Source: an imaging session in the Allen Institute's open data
# Movement switches the upper visual cortex into a state of large, repeatable responses

The excitatory cells near the top of a mouse's visual cortex are quiet. In this session a typical one produced a detectable burst about once every 45 seconds, although films played without a break. How much of a film these cells reported depended on what the body was doing. The mouse alternated between long spells of fast running and rests of up to several minutes, so every moment of one repeated film was seen in both conditions.

Running tripled the cells' calcium response, almost regardless of speed, and fidgeting on the spot did about half as much. The effect was nearly gone two to three seconds after a stop, and it tended to be strongest when the mouse set off after a long rest. It made events both larger and more frequent, and in some cells it changed which of two film moments was preferred.

## The cells and the experiment

Layer 2/3 of the primary visual cortex combines signals arriving from the eye, by way of the thalamus and layer 4, with feedback from other areas and with inputs that report the animal's state. Its pyramidal cells send the result to higher visual areas and deeper layers. Local inhibition keeps most of them below firing threshold most of the time, so a modest change in excitability can greatly alter their output.

Here the calcium indicator GCaMP6f was expressed in excitatory cells marked by Cux2, a gene of the upper cortical layers. The mouse was a 14-week-old female, head-fixed on a running disc. Viewing was passive, with no task or reward. She saw 55 film clips once each, and halfway through them an 81-second film 20 times in a row. Over 77 minutes she ran 58% of the time, at a median of 48 cm/s, and was fully still for 25%.

A two-photon microscope sampled eight planes 9.5 times a second. They were stacked from 75 to 250 µm deep in one column 400 µm wide. Of 762 distinct cell bodies, 681 gave enough clean events to study.

An "event" below is a calcium transient well above the noise. It is probably a burst of spikes, because imaging of this kind often detects fewer than 10% of single spikes (Huang et al., 2021, eLife). "Activity" is the calcium signal within events, with each cell weighted equally, so it leaves out slow shifts in brightness. All measurements come from this one mouse unless another study is named.

## 1. Cells fire rarely, and nearly all active cells follow the film

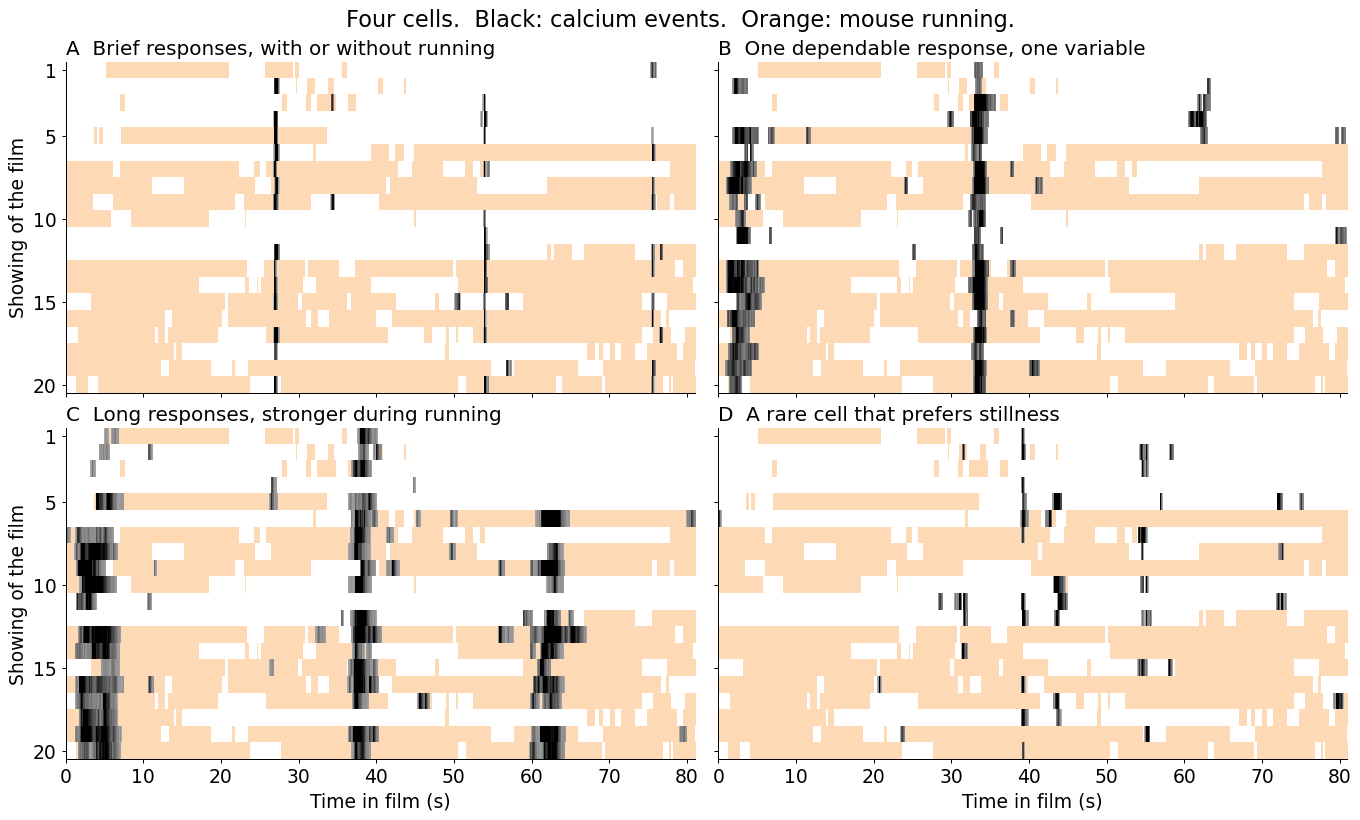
Each panel shows one cell over the 20 showings, with running shaded orange. The first three cells are among the most reliable recorded.

The median cell produced 1.3 events a minute, and the middle 80% of cells ranged from 0.4 to 2.6. A typical event doubled the cell's fluorescence and lasted 0.8 s. At any instant 2.8% of cells were active, and never more than 12%. Events were very unequal: a cell's largest tenth carried 40% of its signal.

For 623 of the 681 cells (91%), activity recurred at the same film moments more often than chance allows. The typical cell's response was concentrated into the equivalent of 5 of the 81 seconds. Even at its best moment it fired on only 45% of showings, against 5% at a random moment. Neighbours had little in common. Responses of cells 50–100 µm apart correlated at about 0.01, no more than those of cells on opposite sides of the field.

Cells that seemed to ignore the film were mostly cells that hardly fired. Of the 58 that showed no locking to it, 32 gave fewer than ten events in 27 minutes, so few that real locking would often be missed. As a group they were nearly as quiet during the other clips. Among the 532 cells with at least 20 events during the repeated film, only 11 failed to follow it. Another 58 cell bodies, outside the 681, gave fewer than 15 events all session.

There was thus almost no group of busy but non-visual cells. The likely explanation is a high threshold, crossed only when a scene closely matches a cell's inputs. The quiet cells may prefer things that were never shown. Wholly silent cells are easily missed under the microscope, so their true share is unknown.

## 2. Movement triples the response and acts like a switch

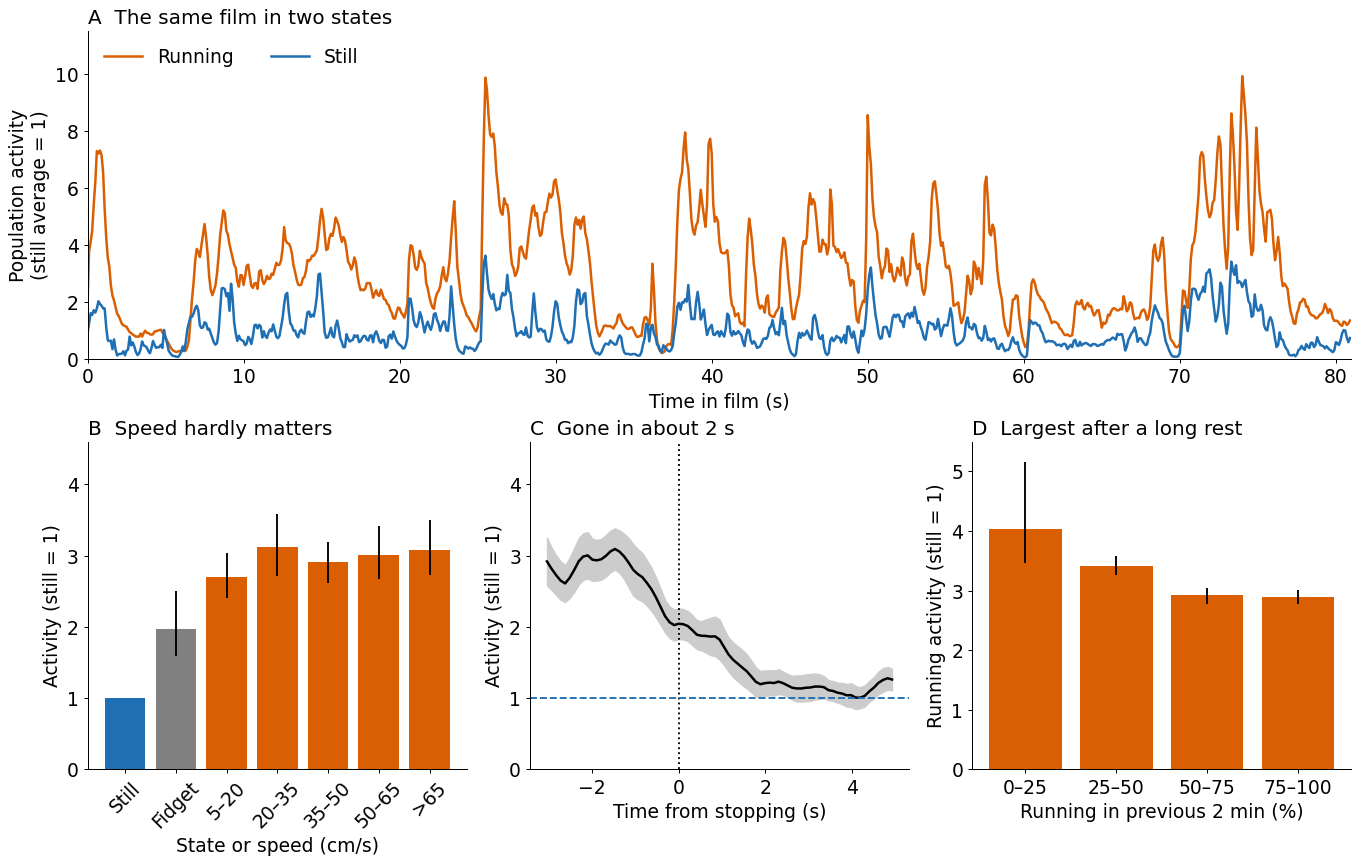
At the same film moments, population activity was 3.0 times higher during running than during stillness (panel A; 95% interval 2.7–3.4, the kind of interval the error bars show). The factor was 3.2 in the first ten showings and 2.8 in the last ten. For the clips shown once, where scenes could not be matched, it was 2.3. The film stayed in control throughout. Its weakest passages left the population nearly silent even in a running mouse, which suggests that movement mainly amplified visual drive.

Speed hardly mattered (panel B). Activity was 2.7 times the still level at 5–20 cm/s and 3.1 times above 65 cm/s. The mouse almost never walked steadily, so the low speeds were mostly brief moments on the way into or out of a fast run. Travel was not even necessary, however. When she only rocked the disc back and forth, perhaps while grooming or shifting posture, activity doubled, and vigorous rocking did more than gentle rocking. The effect thus grew over the smallest movements and then levelled off.

The change was quick. Activity began to climb in the second before the disc reached running speed. Over 27 clean stops it fell as the mouse slowed, and two to three seconds after the stop it was only 1.2 times the still level (panel C, with standard error shaded). Pauses of 2–12 s were as quiet as rests of more than 30 s, at 0.97 and 1.01 times the still average. A slowly fading arousal should have kept the cells lively through short pauses, and it did not. A fast change in arousal cannot be separated from movement itself, because pupil size was not available.

Brain movement and stray light are unlikely causes. Recording noise rose only 2% with running. At a cell's preferred moment, its body brightened about twelve times more than the tissue around it.

Enhancement by running is well known. Electrical recordings of mouse primary visual cortex under gratings give a factor of about 1.4 (Liska et al., 2024, eLife). The larger factor here probably owes something to the indicator, which favours bursts. It should not be read as a tripling of spikes.

The switch-like form points to an input that reports whether the animal is moving, whatever its speed. Acetylcholine-releasing axons in visual cortex carry such a signal, but stimulating them left layer 2/3 responses unchanged (Yogesh and Keller, 2024, eLife). Another candidate is release from inhibition, in which VIP interneurons silence the somatostatin interneurons that restrain pyramidal cells. That account is disputed, since both types become more active with running during visual stimulation (Pakan et al., 2016, eLife). This session constrains the timing of the mechanism but does not identify it.

## 3. The first running after a rest tends to have the largest effect

During the repeated film, the boost also depended on the preceding minutes (panel D above). When the mouse had run for less than a quarter of the previous two minutes, running raised activity to 4.0 times the still level. When she had run for more than three quarters, it reached 2.9 times. Fresh running was therefore about 40% more effective (95% interval roughly 20–80%), although it was slower, at 40 against 51 cm/s.

This was more than a jolt at the first step. Leaving out the first three seconds of each bout still gave a 33% advantage. Running alters blood volume and can dim the image, but background brightness differed by only about 5% between these conditions, while the number of events differed by 27%.

The evidence is thinner than for the main effect. Within the repeated film it rests on 56 seconds of fresh running, mostly from three occasions. In the clips that followed, with 90 seconds of fresh running but unmatched scenes, the advantage was only about 10% and could have been chance. Across the session the mouse set off after a long rest eight times. The first half-minute exceeded her usual running level by a median of 26%, although three of the eight starts were within about 10% of it.

One guess is that two signals add together: a fast one tied to movement, and a surge of alertness on leaving rest, perhaps carried by noradrenaline. Alternatively, the cells or their synapses may slowly adapt to the high activity that running brings.

## 4. Running favours large events, which follow the film best

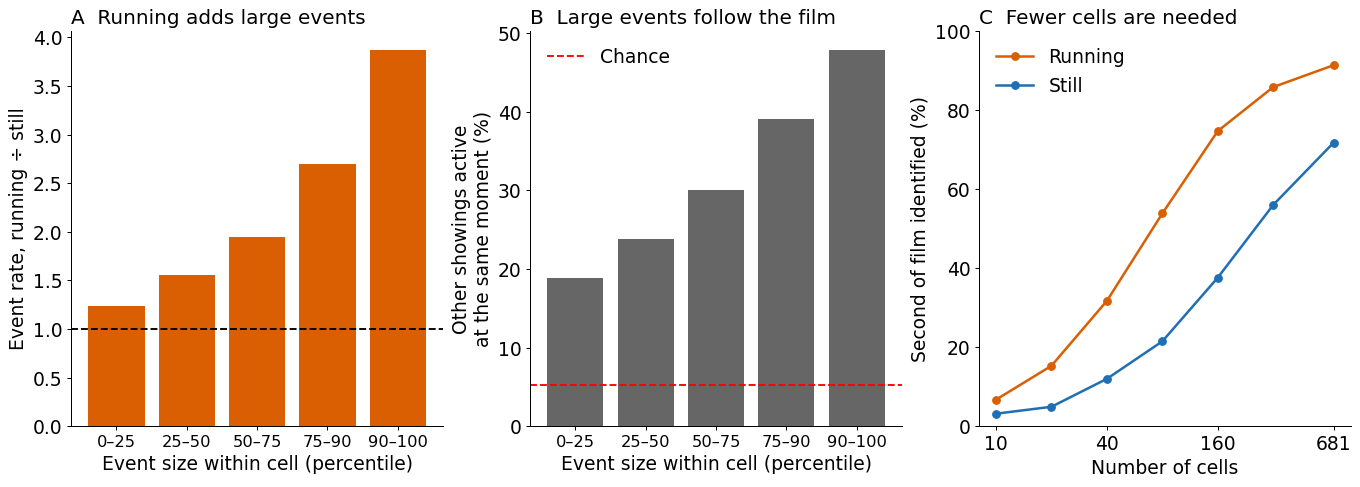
Events were 1.8 times more frequent during running, at 1.68 against 0.94 per cell per minute, and a typical cell's events were about 1.6 times larger. The increase was lopsided (panel A). The smallest quarter of each cell's events became only 1.2 times more frequent, while the largest tenth became 3.9 times more frequent. That tenth supplied under a fifth of the extra events but half of the extra signal. Events lasting over 2.4 s were four times more common.

This pattern needs no special mechanism for bursts. Roughly doubling every calcium signal would lift small transients above the noise and turn middling ones into large ones, giving the same rise in rate and an even more lopsided increase.

Large events were the most faithful (panel B). When a cell gave one of its largest events, it was active at that same film moment on 48% of the other showings. For its smallest events the figure was 19%, and chance was 5%. At a cell's best moment, running raised the probability of a response from 28% to 54%.

The population's events also described the film much better (panel C). About 47 cells were active in a given second of running, against 21 in a second of stillness. From one second of activity on a held-out showing, the correct second of the film could be identified 91% of the time during running and 72% during stillness, where guessing gives 1.2%. A random 160 cells in the running mouse did as well as all 681 in the still mouse. The gap remained, at 87% against 60%, when each state was judged against an equal number of its own examples.

Better decoding during running agrees with earlier work (Christensen and Pillow, 2022, Nature Communications). One possible cause is that movement brings cells closer to threshold, so that a well-matched scene that would have drawn a spike or two now draws a burst. Because imaging misses most lone spikes, it probably exaggerates the gap between the states.

## 5. The boost differs between cells, and between moments in one cell

Running significantly raised activity in 398 cells (58%). Each cell's susceptibility carried over from one set of films to another, with a rank correlation of 0.46. The 253 cells boosted most during the single clips were boosted 5.2-fold during the repeated film.

Suppressed cells were rare. Only eight, about 1%, were at least halved by running in both sets of films. Seven of these still followed the film, so they were visual cells that worked best at rest, like cell D in the first figure. Suppression by the film itself could not be measured reliably, since a cell that is silent 97% of the time has almost no signal to lose.

Within a cell, running did not scale all responses equally. Cell C in the first figure answered a moment near 38 s in either state, but answered one near 62 s only when the mouse was moving. In some 260 cells with several preferred moments, the most and least boosted moments were found on half of the showings. On the other half they were boosted 5.3-fold and 2.5-fold. On average their order reversed: the favoured moment gave little more than half the response of the other during stillness, and about 15% more during running. The reversal appeared in 23% of these cells, against 8% that swapped the opposite way. A single gain for the whole cell cannot produce this imbalance, nor can the indicator's bias towards bursts.

The reshaping was partial. In 266 cells that were reliable in both states, the two response profiles had a median correlation of 0.82 once noise was allowed for. Movement may strengthen some of a cell's inputs more than others, or weaken inhibition from the surrounding scene. A plainer explanation remains open. The eyes may sit differently during running, which would bring different parts of the picture onto each cell's receptive field. Eye position was not available.

## 6. Cells at the top of the layer are the quietest and most selective

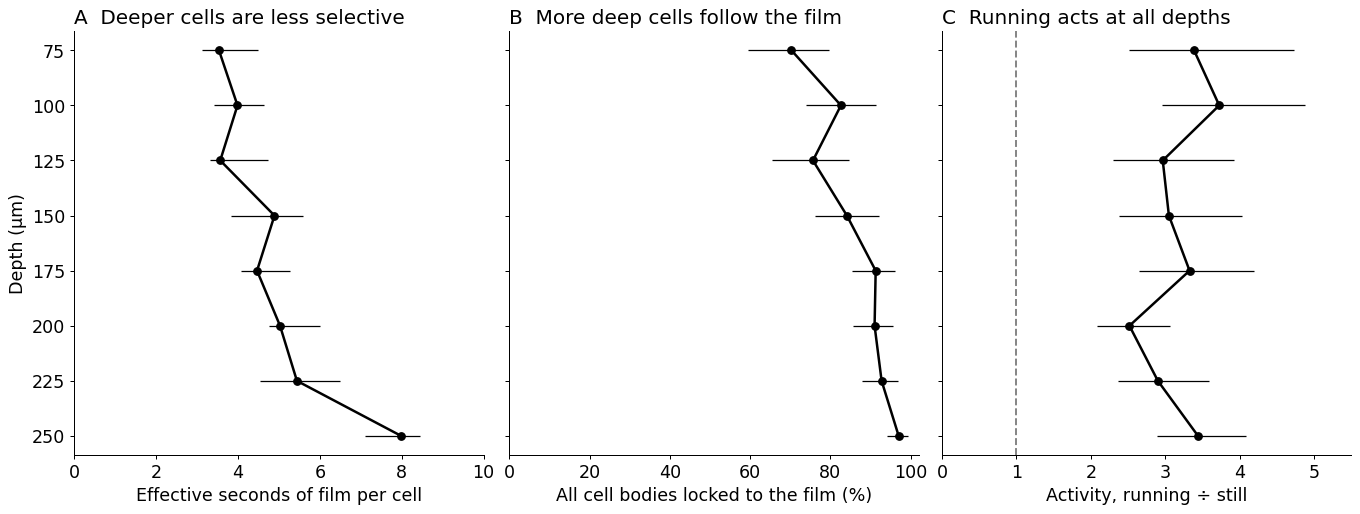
The stacked planes revealed a gradient over less than 200 µm (panel A). Cells at 75–125 µm concentrated their responses into the equivalent of 3.7 s of film. At 150–175 µm the figure was 4.7 s, and at 200–250 µm it was 6.4 s. The shallow cells also fired less, at 0.9 against 1.4 events a minute.

The rank correlation between depth and breadth of response was 0.38 across cells, and 0.36 after allowing for signal quality. The deepest plane contributed heavily, partly because its events lasted longer. A weaker gradient remained without that plane (0.21), and also when only the peak times of events were considered (0.22).

Nearly silent cells gathered at the top. They made up 17% of shallow cell bodies and only 3% of deep ones, although they were also dimmer, which may have hidden some of their events. Counting every cell body, the film drove 76% of shallow cells and 94% of deep ones (panel B). The effect of running barely changed with depth. It raised activity 3.3-fold in shallow cells and 2.9-fold in deep ones, with no trend across individual cells (panel C).

In anaesthetised mice viewing gratings, the responsive fraction nearly doubles from upper layer 2 to layer 4, while orientation selectivity falls and direction selectivity rises (O'Herron et al., 2020, eNeuro). The present cells show a milder rise in responsiveness, over a shallower range and in an awake animal. Superficial cells may look unresponsive when the stimulus set is too small to contain what they prefer. A plausible cause of the gradient is that deeper cells receive more direct drive from layer 4 and the thalamus, so that more scenes carry them past threshold.

## 7. Twenty showings did not wear the response down

Within either behavioural state, activity showed no trend over the 27 minutes of repetition. During running, the repeated film evoked about as much activity as the once-shown clips that followed it, and a third more than those before it, although their content differed. The pattern across cells was equally steady. Running-state patterns correlated at 0.46 whether they were one or two showings apart or ten or more.

Some individual cells did change. Of 344 with enough responses during running, 31 grew stronger and 30 weaker, where chance predicts about nine of each. Such changes partly tracked the cell's resting brightness (rank correlation about 0.3), so a slight drift of focus probably contributed. They are weak evidence for plasticity.

The remaining variability was largely private. Once the film and the behavioural state were accounted for, fluctuations in two cells correlated at only 0.003 on average, rising to 0.04 for cells with very similar preferences. Even two preferred moments of the same cell varied independently from showing to showing (correlation 0.01), so whatever made a cell miss one moment had passed by the next. A similar independence has been reported across weeks (Xia et al., 2021, Nature Communications). Because the cells fail separately, a few hundred unreliable ones can together give a dependable account of the film.

## What this says about the circuit

In this mouse, the film determined which upper-layer cells could fire, depth was related to how active and selective they were, and movement, or the arousal that comes with it, strongly affected whether they answered with a large burst. A few seconds of behaviour changed the output of the layer far more than 27 minutes of repetition did.

This matters for studies of learning. Training often changes when and how much a mouse moves. In cells like these, a change in running or fidgeting could alter response size, and even apparent preference, without any learning in the visual cortex itself.

